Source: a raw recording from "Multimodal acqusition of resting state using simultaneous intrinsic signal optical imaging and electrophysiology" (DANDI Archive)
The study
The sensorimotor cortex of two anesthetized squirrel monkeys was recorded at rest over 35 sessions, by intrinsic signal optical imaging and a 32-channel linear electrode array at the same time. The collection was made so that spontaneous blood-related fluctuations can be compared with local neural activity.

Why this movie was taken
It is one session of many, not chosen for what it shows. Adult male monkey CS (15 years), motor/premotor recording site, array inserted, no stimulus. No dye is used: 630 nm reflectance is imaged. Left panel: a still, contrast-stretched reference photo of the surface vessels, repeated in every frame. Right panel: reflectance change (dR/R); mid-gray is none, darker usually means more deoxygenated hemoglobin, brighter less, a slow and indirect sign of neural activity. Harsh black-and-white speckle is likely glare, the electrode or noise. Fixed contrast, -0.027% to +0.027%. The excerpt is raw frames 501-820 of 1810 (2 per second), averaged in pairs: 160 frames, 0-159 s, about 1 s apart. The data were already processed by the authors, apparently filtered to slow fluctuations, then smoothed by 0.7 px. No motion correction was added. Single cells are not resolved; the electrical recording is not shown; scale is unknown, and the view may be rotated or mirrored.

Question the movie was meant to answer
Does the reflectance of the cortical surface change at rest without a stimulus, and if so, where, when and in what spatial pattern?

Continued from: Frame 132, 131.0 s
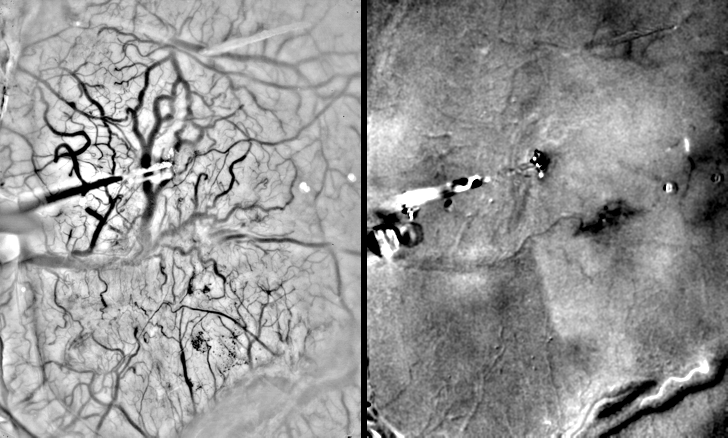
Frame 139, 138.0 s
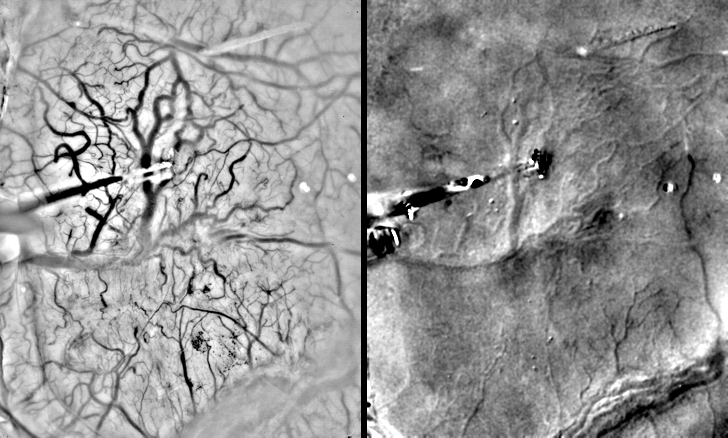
Deoxygenated blood now probably lies mainly in vessels, while the tissue that held it recovers, although slight displacement is also sharpening vessels everywhere. At the distant margin, the dark tissue patch peaked near 133 s and largely cleared by 137 s, whereas the adjoining vessel darkened progressively along its length from 132 s, became continuous by 134 s and remains dark. Tissue before vessel fits a vein draining that patch, although dilation could also darken it.

The focus beyond the array tip shrank after 136 s to a remnant at its loops. Across the transverse vessel, the bright sector faded and its branching vessel emerged dark from 134 s, sharpening since, probably again as a vein. Here the tissue was losing brightness at the same time, so a wider fall in venous oxygenation is equally plausible.

From 134 s, bright and dark banks strengthened along the transverse vessel, and fine vessels near the tip gained relief as the shaft flipped contrast. Paired bright and dark vessel edges across the field were stronger at 134-137 s than at any earlier time, so some of the new vessel contrast is probably brain displacement rather than blood. The straight border faded meanwhile, so contrary to my 131 s reading, border and relief need not share one cause.

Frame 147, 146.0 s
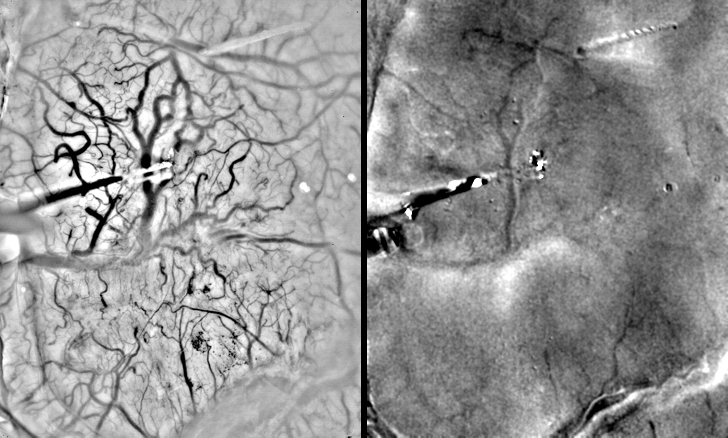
The cortex beyond the array tip regained oxygenated blood only briefly. Its dark remnant gave way to a bright patch by 141 s, which peaked at 142-143 s and is almost neutral now, far shorter than the previous two brightenings, so the rebound's duration varies. Across the transverse vessel, a bright spot present by 141 s lengthened into a curved band along the bank by 145-146 s. Inflow may have spread along neighbouring supplies, though surface fluid could trace the same curve.

Farther out, the branching vessel paled by 141-143 s while tissue at its branches darkened; its trunk then darkened again by 145-146 s. Tissue before trunk fits venous drainage.

The distant-margin vessel faded as vessels beside the array tip and along the opposite edge darkened sharply by 145 s. Venous changes are therefore regional, not one shared swing. A bright vessel running beside a dark one near the tip could reflect different blood oxygenation or displacement. The ripple relief vanished by 141 s while the straight-edged sector stayed visible, further separating the two.

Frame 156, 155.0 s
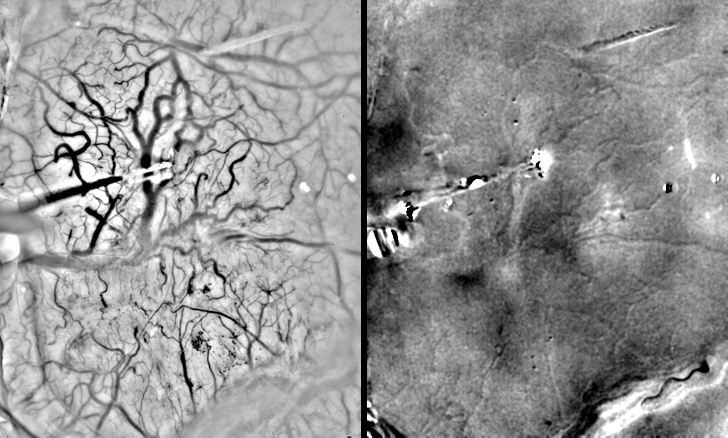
Venous oxygenation probably recovered across the array side while new local deficits formed on both sides of the transverse vessel. The dark vessels beside the array tip and along the opposite edge paled together from 150 s and were largely clear by 154 s, which fits a shared regional venous change. However, the shaft flipped contrast and fine ripple relief returned over the same seconds, and the vessel beside the tip now carries a bright strip, so slight displacement may contribute.

Across the transverse vessel, the curved bright band shrank to a small remnant, while a compact dark focus appeared on its array-base side at 150 s, deepened in place through 154 s and has softened slightly. Similar foci followed brightening of this bank before, which fits a small supply unit that overshoots and then undershoots, though the slow-band filtering also adds opposite swings and pooled fluid remains possible. Between the array tip and the transverse vessel, tissue has darkened more diffusely and steadily since about 150-152 s.

Beyond the tip, faintly dark loops gave way to a bright patch by 154 s, another rebound. Near the coiled vessel, marginal tissue reversed from bright to dark while the vessel stayed faintly bright; drainage would predict darkening next.

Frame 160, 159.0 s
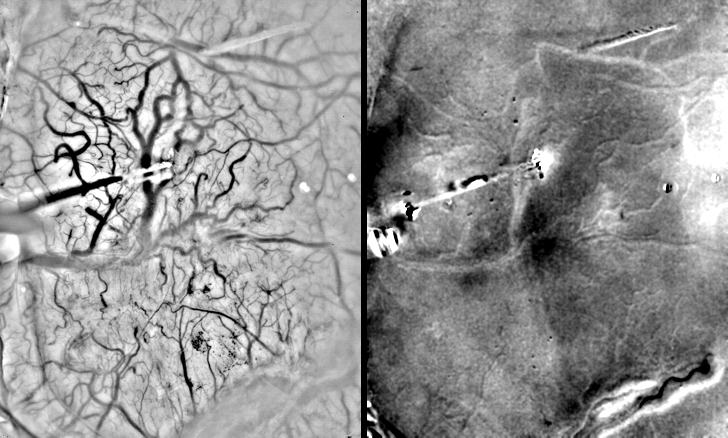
The veins across the array side are probably gaining oxygenated blood while a patch of cortex beside them loses more of it. The tissue between the array tip and the transverse vessel, already dim at 155 s, kept darkening, condensed into a dense focus at that vessel by 158 s, and by 159 s extended as a dark band past the tip. Meanwhile vessels along the opposite edge brightened from 157 s, and the transverse vessel brightened toward the array base by 158-159 s. Vessels brightening beside darkening tissue cannot be draining that deficit yet, so a wider venous rise is likelier; paired bright lines along the transverse vessel, with growing relief elsewhere, also allow narrowing or displacement. The rebound patch beyond the tip peaked at 156-157 s and is fading.

The distant-margin tissue brightened strongly from about 155 s, ending sharply at a vessel, where surface fluid remains possible. The coiled vessel stayed bright although its marginal tissue darkened further, so the drainage prediction from 155 s is not met so far. Across the transverse vessel, the compact focus faded. The resting cortex thus ends as it began: a shifting mosaic, whose neural contribution these images cannot establish.

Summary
Neurons and glia in this motor/premotor cortex consume oxygen. Arterioles resupply it and veins drain it, so 630 nm reflectance follows the local balance between deoxygenated hemoglobin and blood volume. With no stimulus, that balance shifted as a mosaic over seconds to tens of seconds. The most active site lay beyond the array tip. It brightened around 9-13 and 25-27 s, darkened into a dense focus at 40-50 s, and was near neutral by 53 s. It was bright from 57 to 80 s with peaks at 60 and 71 s, dark at 89-104 s in two pulses, bright at 108-121 s, dark from 124 s with a remnant to 138 s, and then rebounded briefly at 142-143 s and again at 154-158 s. Cortex across the transverse vessel made its own swings, sometimes opposed (44-55 s), sometimes shared (72-74 s, 103 s). Vessels often changed after nearby tissue, fitting venous drainage, but distant vessels also changed together, as at 46-51 and 145-154 s, so wider venous changes probably overlie local ones. Vessel relief was strongest near 51 and 136 s, however, so slight brain displacement contributes to some of this. By 159 s a new dark focus had formed between tip and vessel. Surface fluid also remains a confound.

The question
Yes: reflectance changed repeatedly without a stimulus. The movie answers whether, when and where clearly within this excerpt for local changes, but leaves the cause open. Near-neutral cortex at 0 s held a dense dark focus beyond the tip at 44 s, again at 94 s and, more fragmented, at 124 s, with bright phases at 60, 71 and 109-117 s. The pattern combined compact foci, broader patches with vessel-aligned edges, and vessels, with neighbours often opposite in sign (44, 55, 94 s). Two limits come from processing. The field average stays at zero throughout, so a swing of the whole cortex cannot be seen and some of the opposition may be created by its removal; in awake mouse cortex such a shared component is large and follows arousal (PMC4922613). Nearly all the signal lies between about 0.01 and 0.1 Hz, so the filter shapes both the pace and the opposite swings around each event. Fixed contrast saturates, hiding true amplitudes. The exposure's edge and paired vessel edges are least trustworthy. Neural origin cannot be judged without the electrical recording.

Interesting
1. The cortex beyond the array tip formed three dark foci, each after a bright phase, and its small loops darkened first before the second and third. This could be one supply-and-drainage unit; whether it overshoots and undershoots needs unfiltered data. The first two foci formed while vessels showed little sign of displacement, which argues against movement. I am confident of the recurrence, moderately of a blood origin, and unsure of the unit. Laser speckle flow and two-wavelength oximetry could test it, with fluid excluded under a sealed window.

2. The transverse vessel tended to follow the tip patch by about 2-4 s, and the distant-margin vessel followed its tissue by about 2 s, suggesting venous drainage. One branching vessel, dark at 31 and 103-109 s and bright at 13, 43 and 94-99 s, instead changed nearly in step with its tissue. My confidence is moderate, because saturation blurs these delays, at 119 s vessels faded while the patch stayed bright, and at 155-159 s the coiled vessel did not follow its tissue. Artery-vein identification, motion-corrected lag maps and diameter measurements would test this.

3. A straight-edged sector across the transverse vessel darkened at 103 s and brightened at 117-119 and 131 s within the same border. It could be a supply territory or a fluid edge; confidence is low. Tracer angiography could map arterial supply, and rinsing the surface could show whether the border survives.

